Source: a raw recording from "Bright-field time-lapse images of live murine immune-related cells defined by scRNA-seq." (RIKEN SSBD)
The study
The depositors filmed single live mouse cells in bright field, then isolated each with an automated cell picker and profiled it by single-cell RNA sequencing, which gave its type. One set covers three cell lines (T cell, leukemia, hematopoietic progenitor); the other covers primary peripheral blood mononuclear cells (CD4+ T, CD8+ T and B cells).

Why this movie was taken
It is one of many such recordings, made to pair label-free images of a cell with its sequenced identity. It shows one primary mouse cell typed as CD8+ T. No treatment, stimulus or control is recorded; medium, temperature and substrate are unknown. Greyscale transmitted light, Nikon Ti2-E, 20x objective, one focal plane; brightness is optical contrast and depends on focus, with no reporter. 30 frames, 1 min apart, 0 to 29 min. The field is a 32 x 32 µm crop, enlarged 4x (bicubic) from 100 x 100 px to 0.08 µm per pixel, with fixed contrast and no frames averaged. The crop appears to be re-centred on the cell (inferred), so travel across the dish cannot be read. Any other cell in view is of unknown type.

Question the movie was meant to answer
What do the outline, internal texture and shape of a live CD8+ T cell look like over about half an hour, and do they change?

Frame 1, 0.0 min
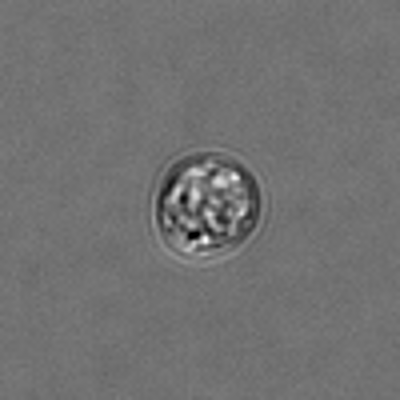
This CD8+ T cell is rounded and unpolarised as filming begins. CD8+ T cells circulate in the blood, read peptide on MHC class I with their T cell receptors, and can mature into killers of infected or tumour cells. In resting lymphocytes generally, a large nucleus packed with heterochromatin nearly fills the cell, leaving a thin cytoplasmic shell with mitochondria, a few lysosomes and the centrosome. Under the membrane, an actomyosin cortex holds the cell round in suspension. Chemokine or integrin signals can break that symmetry into a leading edge and a trailing uropod.

The smooth, nearly circular outline, about 8 to 9 µm across, shows no lamellipodium, uropod or bleb, and an intact boundary suggests a cell that is not overtly dying. The coarse interior mottling probably combines chromatin clumps with overlying organelles; unlabelled, at one focal plane, these cannot be separated. The strongest contrast lies off-centre near one edge, perhaps where the cytoplasm is thicker and holds dense vesicles, mitochondria or a lipid droplet. Size and texture alone cannot say whether the cell is naive or activated.

The recording asks whether this shape and texture hold over half an hour, with no known stimulus, so changes would reflect the cell's own activity or its unrecorded surroundings.

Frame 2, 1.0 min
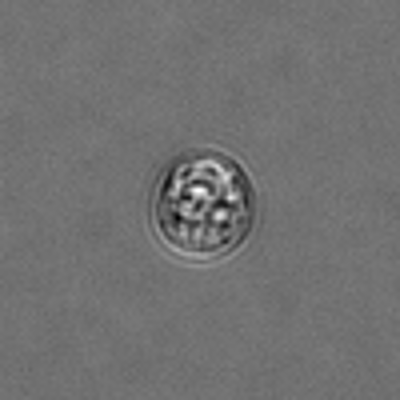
The T cell keeps its rounded, unpolarised shape but presents a different interior, most simply because the whole cell has turned or shifted in height. Almost no part of the earlier mottling can be matched after one minute: the strong contrast near one edge is gone, and nested arcs and a bright round body now lie deeper inside. Interphase chromatin generally moves only fractions of a micrometre in a minute, so a rearrangement this complete is unlikely to be the nucleus remodelling itself. A loosely attached cell could roll and bring another side into the focal plane; a focus change alone could also redraw the texture. Vesicles and mitochondria carried along microtubules may add to it, but one-minute sampling cannot separate these.

The outline is perhaps slightly narrower, still without a protrusion or bleb. The cortex therefore seems to hold its tension evenly, with no sign of a leading edge. The earlier off-centre contrast should not be read as a fixed cell pole.

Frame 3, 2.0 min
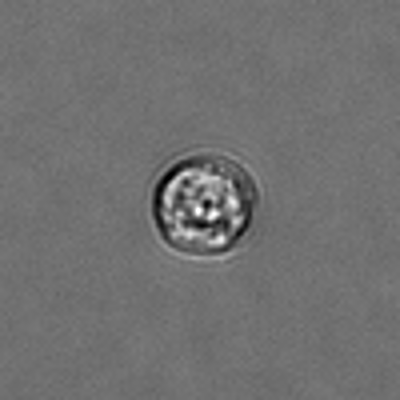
The T cell may be making its first small departure from symmetry, with a thin, organelle-poor crescent of cytoplasm on one side. The crescent is roughly 1 to 1.5 µm wide and nearly free of the mottling that fills the rest of the cell, and the outline steps inward where it ends. This could be a shallow bleb, where the membrane lifts from a locally weak cortex and cytosol flows in, or a broad actin-filled bulge excluding organelles. Without an actin label the two look alike. A turning cell could also have brought an existing cytoplasmic cap beside the off-centre nucleus into profile, although that would less readily explain the step. One frame cannot decide.

The interior has again been redrawn almost completely, and the rim is darker and thicker opposite the crescent. Continued turning or a change in height still fits best, perhaps with some cortical activity added. The cell remains about 8 µm across, without an elongated body or uropod, so it is not polarised for migration.

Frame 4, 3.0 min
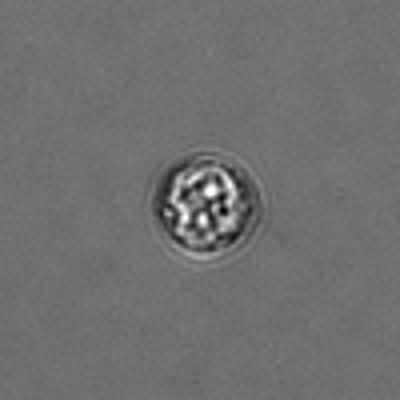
The T cell has lost the sharp step beside its organelle-poor crescent, but a smooth, pale margin still lies along that flank and now reaches farther around it. If the crescent was a bleb, its neck has relaxed or turned out of profile. In cytotoxic T cells that bleb because Arp3 was depleted, a bleb roughly 3 µm across swells in about 19 s and retracts in about 32 s, while control cells showed none (PMC7028084), so a bleb could come and go between frames. A broad actin-filled bulge spreading along the cortex would also fit, as would a cytoplasmic cap seen from a new angle. The margin's persistence does not decide between these, because the edge fringes changed as well.

Inside, a bright, indented contour encloses most of the mottling. It may trace the nuclear boundary, with thin cytoplasm and a small granule outside it, but without a DNA label this is a guess. The softer rim and extra fringes point to a height or focus change, which could itself redraw the contour. The cell stays about 8.5 µm across and nearly round, so it has not polarised.

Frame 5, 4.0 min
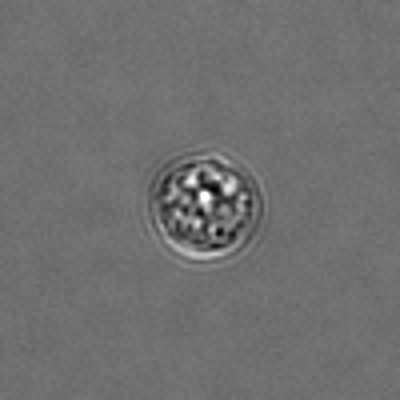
The T cell stays round and unpolarised, but its surface now rises into a small, low peak at one point on the edge. The peak is about 1 µm wide and only a fraction of a micrometre high. It could be a ruffle or a cluster of microvilli, which lymphocytes generally carry on actin cores, or a very small bleb. A turning cell could also have brought an existing fold into profile, so this single appearance does not establish new protrusive activity.

The indented internal contour has broken up into finer mottling, which weakens its reading as the nuclear boundary; a nucleus would hardly lose its outline in a minute, whereas a new orientation or focal height would easily hide it. A pale margin now surrounds most of the cell, brightest on one side, so it looks more like an edge effect of height or focus than a local zone of cytoplasm. A bright central body and a second spot about 2 µm from it may be those seen a minute ago, each shifted by well under 1 µm, but the match is uncertain. The diameter has hardly changed, with no sign of swelling or shrinkage.

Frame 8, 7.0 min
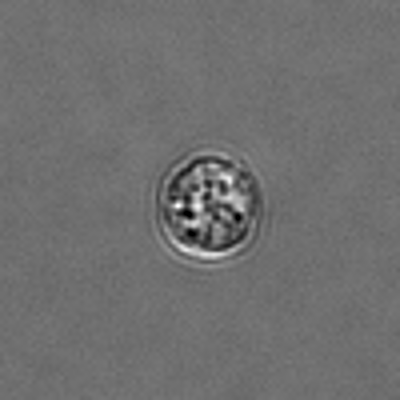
The T cell keeps changing its surface subtly without breaking symmetry for migration. The small peak was gone within a minute, so it was a brief fold, ruffle or bleb, or one that turned out of profile. One flank then flattened slightly, and now a different flank is flattened while a low bulge, with a weaker rim and an organelle-sparse zone about 1.5 µm deep, sits beside a small notch. It resembles the crescent at 2 min, so the cell may be making shallow, recurring bulges where the cortex yields locally. Alternatively, one lasting cytoplasmic cap could be turning in and out of view.

The interior holds together for longer than a minute at first: two bright bodies about 2.2 µm apart stay within about half a micrometre of their places from 4 to 6 min, and the whole texture at 6 min matches that at 4 min after a turn of only about 10°. That match is lost by 7 min, as the bulge appears, so a tilt that brings both a new side and a new outline into view is a good candidate. The brightest part of the margin stays on the same side throughout, so it is probably optical. The diameter stays near 8 µm, with no uropod or overt death.

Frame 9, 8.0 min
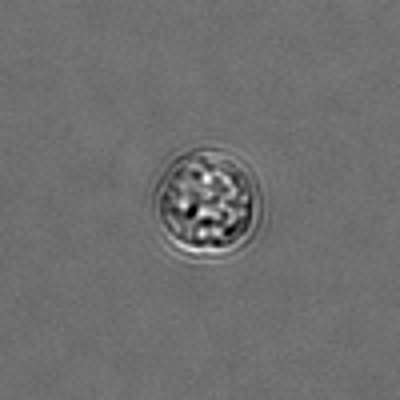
The T cell has rounded up again: within a minute the notch has closed, the flattened flank has filled out and the low bulge no longer stands apart. A smooth, organelle-poor cap about 1 µm deep now lies along the neighbouring stretch of edge, roughly 2 µm around from where the bulge was. The bulge may have retracted while the cortex yielded next to it, or spread sideways as a travelling bleb can in other cells. One lasting cytoplasmic cap carried round by a turning cell would look the same, and nothing here separates these.

Most of the mottling is redrawn, but a dense body with a bright neighbour may be the pair seen a minute ago, moved by only about half a micrometre. If so, the cell turned less this time, or part of the change is organelle movement or focus. A faint dimple in the opposite rim is too slight to interpret. Diameter holds near 8 µm, without polarisation.

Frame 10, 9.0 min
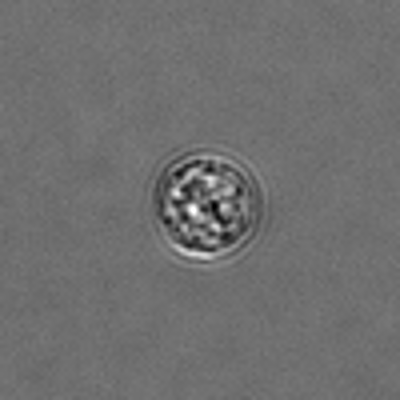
The T cell is now almost evenly round, with the organelle-poor cap no longer distinct and the faint dimple opposite it gone. If the cap was a bleb, the cortex has pulled it back within a minute, as actin reassembly and myosin contraction do in other cells. Turning, or a change in height, could equally have taken a lasting cap out of profile. The second reading gains some weight because a pale margin now rings most of the cell, including where the cap lay, which suggests that focus changed too. A thin, low-contrast crescent along the neighbouring flank could be the cap carried farther round, but it may be only part of that fringe.

The dense body and its bright neighbour cannot be matched to anything here. Finer mottling and a curved dense band have replaced them, so their apparent half-micrometre shift at 8 min is weak evidence for reduced turning. The cell stays near 8 µm across, without swelling, lasting protrusion or polarisation.

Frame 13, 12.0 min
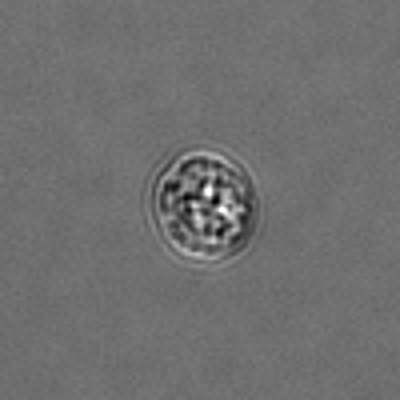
The T cell stays nearly round until about 11 min, when its outline turns slightly angular. By 12 min it has a broad, shallow bulge about 5 µm wide and under 1 µm high, with a soft notch at one shoulder, making the cell roughly a tenth longer than wide. Dense mottling reaches under the raised edge, so this looks less like a cytosol-filled bleb than a broad yielding of the cortex, perhaps with actin pushing. A lobed cell turning into profile would look similar.

Inside, the fine speckle at 10 min gives way by 11 min to two bright, rounded bodies about 2.3 µm apart; two smaller, closer spots at 12 min may be the same pair. They could be vesicles or lipid droplets, or chromatin acting as a lens, and such sudden appearance suggests turning or refocusing rather than new organelles.

The bright margin is now nearly as strong along the bulge as on the side that has been brightest so far, so the raised edge may also lie at a different height. One minute of mild asymmetry is not migratory polarity.

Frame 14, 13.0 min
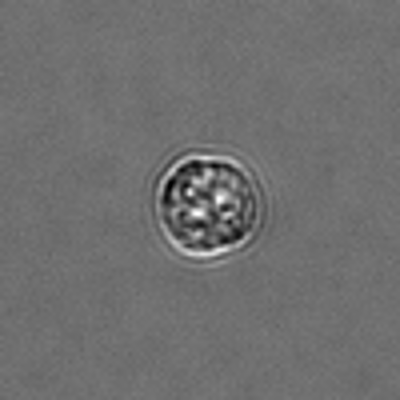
The T cell has drawn back to a nearly round outline: the broad bulge and its shoulder notch are gone within a minute, and the long axis has shortened by roughly half a micrometre to about 8 µm. The interior has come back with it. Two bright bodies about 2.2 µm apart lie within about 0.4 µm of where they were at 11 min, in the same orientation, after the different view at 12 min. A cell that tilted and settled back would change its contents and its outline together like this, so the bulge was probably, at least in part, an uneven cell turning its raised side into profile. A cortex that yielded and was then pulled taut by actomyosin remains possible, and the slight flattening where the bulge had been would fit it. A new shallow dent, only a fraction of a micrometre deep, lies on the roughly opposite flank; it could be local contraction or an existing fold brought into view.

The returning bodies are probably real structures, such as vesicles, lipid droplets or lens-like chromatin clumps, rather than chance speckle. The pale margin is also stronger around most of the edge, pointing to a height or focus change as well. The mild elongation at 12 min did not develop into polarity.

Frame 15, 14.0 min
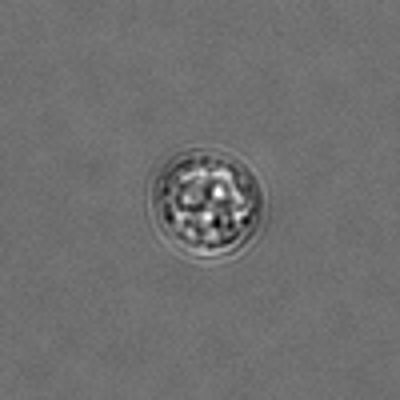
The T cell has rounded off further, and its interior has turned within the focal plane. The two bright bodies, still about 2.1 µm apart, have swung together by about 30° around the cell centre, and the surrounding texture matches the 13 min view after the same turn. Shared movement of this kind suits the whole cell, or at least its nucleus with the organelles around it, turning as a unit rather than vesicles moving separately. The flattened stretch has filled out and the dent on the opposite flank is gone, so neither lasted more than about a minute. The cortex may have relaxed to even tension, but the turn could also have carried both out of profile. The bright margin has faded around most of the edge too, so the height or focus has changed, and the apparent diameter, still roughly 8 to 9 µm, is no proof of swelling.

Inside, a broken bright arc now encloses a rounded body about 2 µm wide and one of the bright bodies, with small dense bodies scattered between the arc and the edge. This would suit a nucleus with chromatin domains inside and mitochondria or granules in the thin cytoplasm around it. The similar contour at 3 min dissolved within a minute, so this remains a guess. No protrusion or polarity has appeared.

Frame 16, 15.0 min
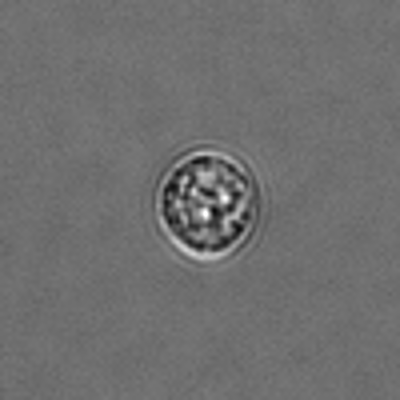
The T cell turns its interior back by about 20 to 30°, to almost the orientation it had at 11 and 13 min. The two bright bodies, about 2 µm apart, return close to their earlier places, and the texture around them matches both of those views without any turn. The cell is therefore rocking rather than rolling steadily in one direction, as a loosely held cell might, and its contents have kept much of their arrangement for four minutes.

A thin, organelle-poor crescent again lies along one flank, about 3 to 4 µm long and under 1 µm deep, where the mottling steps inward and the bright margin is interrupted. A shallow bleb or a broad actin-filled bulge could produce it, as could a cytoplasmic cap brought into profile by the turn. It resembles the earlier crescents, but one appearance cannot show that the same zone has returned. The bright margin is restored around most of the cell, so its height or focus has changed too. The upper part of the broken arc has dissolved, which weakens its reading as the nuclear edge. The cell is slightly oval, by under a tenth, without polarising.

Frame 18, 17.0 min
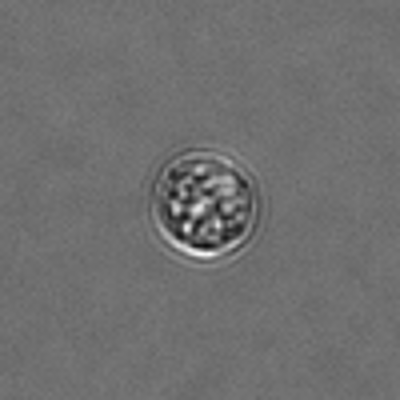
The T cell returns to nearly round, and some of its interior may be turning with it. The crescent is gone by 16 min. A broad pale patch near the edge at 15 min plausibly reappears in each of the next two frames, shifted toward the former crescent by about 20 to 30° a minute around the cell centre. A smaller pale body beside it may move the same way, though less. Shared movement would suit a loosely held cell rolling, more than organelles travelling separately. The central bright spots do not match securely, so tilt or focus must also contribute.

At 17 min the mottling stops short of a weak rim on the opposite flank, leaving a narrow organelle-poor margin. If the turn was that modest, this is probably not the same crescent carried round. A new shallow cortical bulge or a tilted cytoplasmic rim could explain it. The diameter holds near 8 µm, with no polarity.

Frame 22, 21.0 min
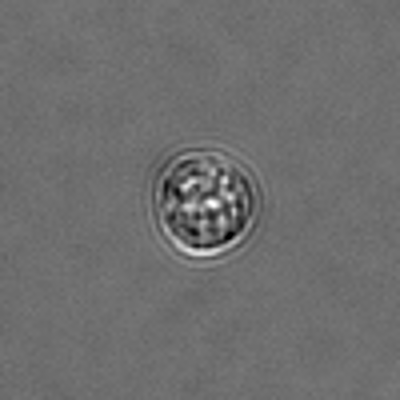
The T cell's interior is more stable than its minute-by-minute redrawing suggests. At 18 min the view differs from 17 min, yet two bright bodies about 2.3 µm apart are back. They and the texture around them match the 14 and 15 min views turned by about 60° and 40°, in the direction the pale patch had been moving. At 19 min much of the 17 min arrangement returns instead: the broad pale patch, the rounded pale body beside it, the central bright streak and several dense spots all lie within roughly half a micrometre of their earlier places. The match is weak at 20 min, and at 21 min the paired bright bodies resemble those at 18 min again. Organelles scattered by transport would hardly reassemble this way. The cell has more probably rolled modestly between 15 and 18 min, and has since rocked or passed reversibly through focus, alternating between two views of much the same contents.

The cortex still shows only passing irregularities. A faint, organelle-poor margin along one flank at 18 min is gone a minute later, and the slightly angular outline at 20 min softens by 21 min. The cell remains about 8 µm across and unpolarised.

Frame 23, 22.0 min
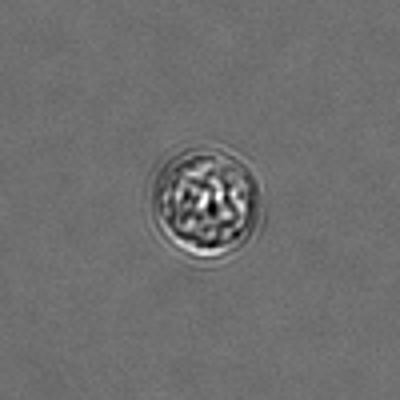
The T cell stays nearly round, but an organelle-poor margin again lies along one flank, about 4 µm long and under 1 µm deep. There the mottling stops at a row of bright patches and the bright edge is interrupted. A fainter clear zone lies on the roughly opposite flank. Two such zones at once, with almost no change in overall width, are not what one bleb would give, and could be a thin cytoplasmic shell beside an off-centre nucleus. However, these are also the two flanks where the edge has been weakest in most frames, even while the interior turned, so the optics may set where they appear rather than a fixed part of the cell. Shallow bulging where the cortex yields remains possible on the broader side.

The interior is mostly redrawn: the single bright central body has given way to two elongated ones just over 1 µm apart, flanking a dense spot. A dense spot near the edge lies within half a micrometre of its place at 21 min, but a dense patch recurs there in many frames whatever the interior shows, so it says little about how far the cell turned. The cell shows no lasting protrusion or polarity.

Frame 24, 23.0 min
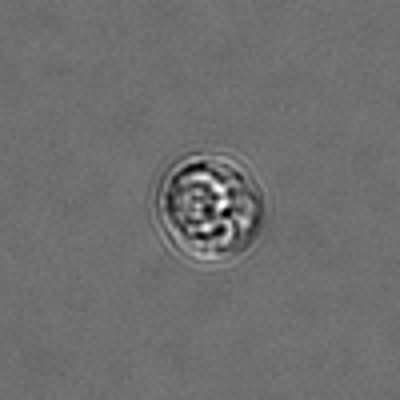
The T cell carries a low bulge, about 4 to 5 µm long and roughly half a micrometre high, on the flank that had the broader organelle-poor margin at 22 min. A shallow notch marks one shoulder, the rim stays weak there, and the contents are sparse toward the other end. The fainter clear zone opposite has gone, replaced by a dense rim with a bright margin. An outline raised on one side only suggests that the cortex may be yielding there, although tilting of a lobed cell remains possible.

Inside, a bright arc now curves around a finely mottled, rounded area about 3 µm across, with dense bodies beside it. This could be a nuclear lobe, but similar contours have dissolved within a minute. No body can be matched securely from 22 min, so the cell has turned or changed height enough to show different contents, and the bulge could have come into profile in the same movement. The slight angularity is not migratory polarity.

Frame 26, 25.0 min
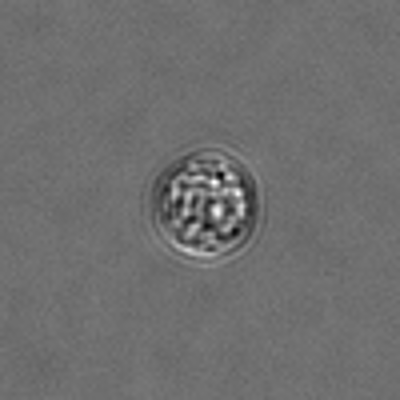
The T cell rounds off and then shows organelle-poor margins on two flanks. The bulge and notch are gone by 24 min, when a nearly continuous bright margin surrounds the cell, so the cortex may have pulled the bulge in, or the raised side may have tilted out of profile.

At 25 min the mottling stops roughly 1 µm short of the edge on two nearly opposite flanks, and a blunt, slightly raised crown lies between them. Margins on both sides would suit thin cytoplasm around a nucleus better than a single bleb. However, they lie on the same two sides of the view where the edge has been weakest in most frames, and the bright margin has faded overall, so optics and a height or focus change could account for much of this, including any apparent widening.

The arc and rounded area seen at 23 min are no longer in view by 24 min. From 24 to 25 min one bright central body perhaps keeps its place to within about 0.3 µm, with a weak overall match of the texture and no turn, so the cell may have moved little in that minute. The crown is too slight and new to call a leading edge, and the cell remains about 8 µm across and unpolarised.

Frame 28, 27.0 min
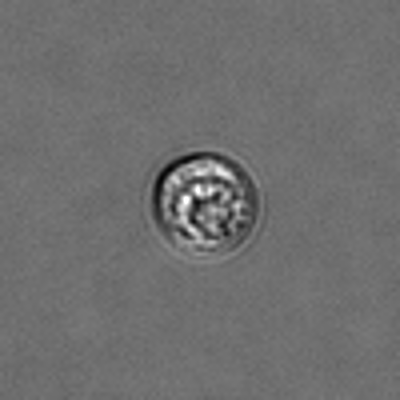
The T cell has lost the raised crown by 26 min, so that slight asymmetry did not develop into a leading edge. The cortex may have pulled it in, or the cell may have tilted it out of profile. The bright margin is restored around much of the edge at the same time, so the two-sided clear zones at 25 min were probably largely a height or focus effect.

By 27 min the cell is smoothly round, with a dense, thick rim along one flank, a bright band just inside it, and broken arcs around a mottled area about 3 µm across, set off-centre toward the opposite, weaker edge. This arc and mottled area resemble those at 23 min turned by about 120°, more closely than chance speckle does. The same part of the cell may therefore have rolled out of view and back, and the contents would have kept their arrangement meanwhile. It could be a nuclear region beneath an uneven cytoplasmic layer, but its identity is a guess. The thick rim resembles the one at 2 min and lies on the same side of the view, so height or focus probably creates much of it. The cell remains about 8 to 8.5 µm across, without a bleb or polarity.

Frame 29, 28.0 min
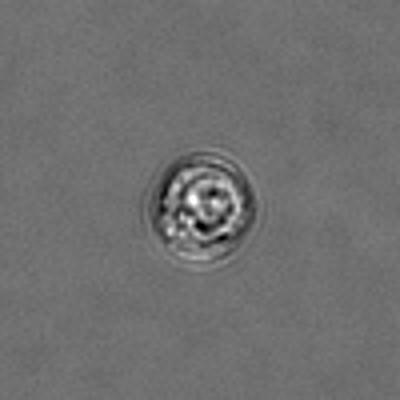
The T cell becomes slightly oval, up to a tenth longer than wide, with organelle-poor margins about 1 to 1.5 µm deep at the two ends of its long axis. The cortex may be yielding at both ends. However, the dense, thick rim of 27 min has broken into weaker, nested fringes, so a height or focus change, or an oval cell tilting, could create much of this.

A bright spot near the centre may persist from 27 min, shifted by about 0.6 to 0.8 µm, but the texture as a whole matches no better than chance, so the amount of turning this minute cannot be judged. Around the centre runs the most nearly closed bright contour so far, 4 to 5 µm across, with small bright bodies clustered outside it on one flank. That would suit a nucleus with vesicles or mitochondria beside it, although nested rings also arise from defocus and earlier contours dissolved within a minute. No uropod or leading edge is evident.

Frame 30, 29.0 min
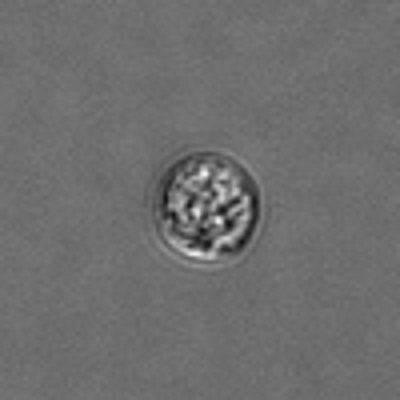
The T cell ends the recording rounded, only slightly oval and still unpolarised. The deep organelle-poor margins at both ends have largely gone: mottling now reaches close to the edge at one end, and a thinner margin remains at the other. The nearly closed contour has dissolved into fine speckle across the cell, so it was probably an effect of height or focus rather than a nuclear boundary. No internal body can be matched securely. A small, smooth wedge beside a slightly flattened flank could be local cortical yielding or thin cytoplasm tilted into view.

Over 29 minutes, the cell keeps its size near 8 to 9 µm and an intact edge, while shallow bulges and notches come and go, usually within a minute or two. A cortex under tension with small, reversible yielding fits this, as does a slightly uneven cell tilting. Its texture is often redrawn from one minute to the next, but patterns return, as from 4 to 6 min and, sometimes turned, between 11 and 21 min. The contents therefore mostly keep their arrangement while the cell rocks, rolls or changes height. This reveals neither activation state nor CD8 identity.

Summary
This CD8+ T cell behaves as a rounded, unpolarised lymphocyte throughout. In such cells generally, a contractile actomyosin cortex balances internal pressure and keeps the surface round, while a large nucleus leaves only a thin cytoplasmic shell for mitochondria, lysosomes and the centrosome. Here the cell stays about 8 to 9 µm across with an intact edge from 0 to 29 min. Its symmetry is disturbed only slightly: an organelle-poor crescent at 2 min, a small peak at 4 min, low bulges at 7, 12 and 23 min, and slight elongation at 12 and 28 min. Most are gone or altered within one or two minutes. Local cortical yielding followed by contraction would explain this, as would an uneven cell tilting. The internal mottling is often redrawn from one minute to the next, but it returns: the 4 min pattern at 6 min, and a pair of bright bodies about 2 µm apart at 11, 13, 14, 15, 18 and 21 min, swinging by about 30° and back and then turning 30 to 40° the other way. The contents therefore mostly hold together while the cell rocks, rolls or changes height. No leading edge, uropod, division or overt death appears.

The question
The movie answers this partly. The outline is clear: this CD8+ T cell is nearly circular at 0, 14 and 29 min, with shallow, passing departures such as the notch and low bulge at 7 min and the broad bulge at 12 min. Its overall shape and size hold, without lasting polarity. Its texture is coarse, with dense and bright bodies. Much of its apparent change is a change of view, since recognisable patterns return, sometimes turned, over up to ten minutes. Organelle movement on top of that cannot be excluded, and nucleus-like contours at 3, 14 and 28 min did not last. A round outline is not a signature of CD8+ T cells. In the same dataset, another CD8+ T cell from this plate shows a tail-like knob and ragged protrusions for about 20 min before rounding up, and one from another plate elongates strongly. A CD4+ T cell from this plate is round in the frames examined. Here the round state may be a resting or poorly attached phase.

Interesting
1. The cell makes shallow bulges at 2, 7, 12 and 23 min. The interior view changed at 12 min and returned at 13 min together with the outline, so tilting explains at least part of that bulge. Blebs are less expected: control cytotoxic T cells showed none, and blebs after Arp3 depletion lasted under a minute (PMC7028084). I am moderately sure the outline changes, but unsure of the cause. Film F-actin and membrane every few seconds in three dimensions; then inhibit myosin II or Arp2/3.

2. The interior turns as a unit: about 30° between 13 and 14 min, back by 15 min, then 30 to 40° the other way by 18 min. The 23 min view also seems to reappear at 27 min, turned by about 120°. The cell may rock and roll about a loose attachment, or its nucleus may turn inside it. I am fairly confident of the turning at 11 to 15 min, less so of the later matches. Take rapid z-stacks with labelled nucleus, mitochondria and a surface marker, with a fixed bead as a focus reference.

3. Organelle-poor margins recur on two flanks at 22 and 25 min, on the sides of the view where the edge is weakest in most frames although the interior turns. They are therefore probably largely optical; those at the ends of the cell at 28 min are less clear. Thin cytoplasm beside the nucleus could contribute. Confidence is low. Label DNA, cytosol and F-actin in three dimensions, and check whether the zones turn with the cell when focus is held.

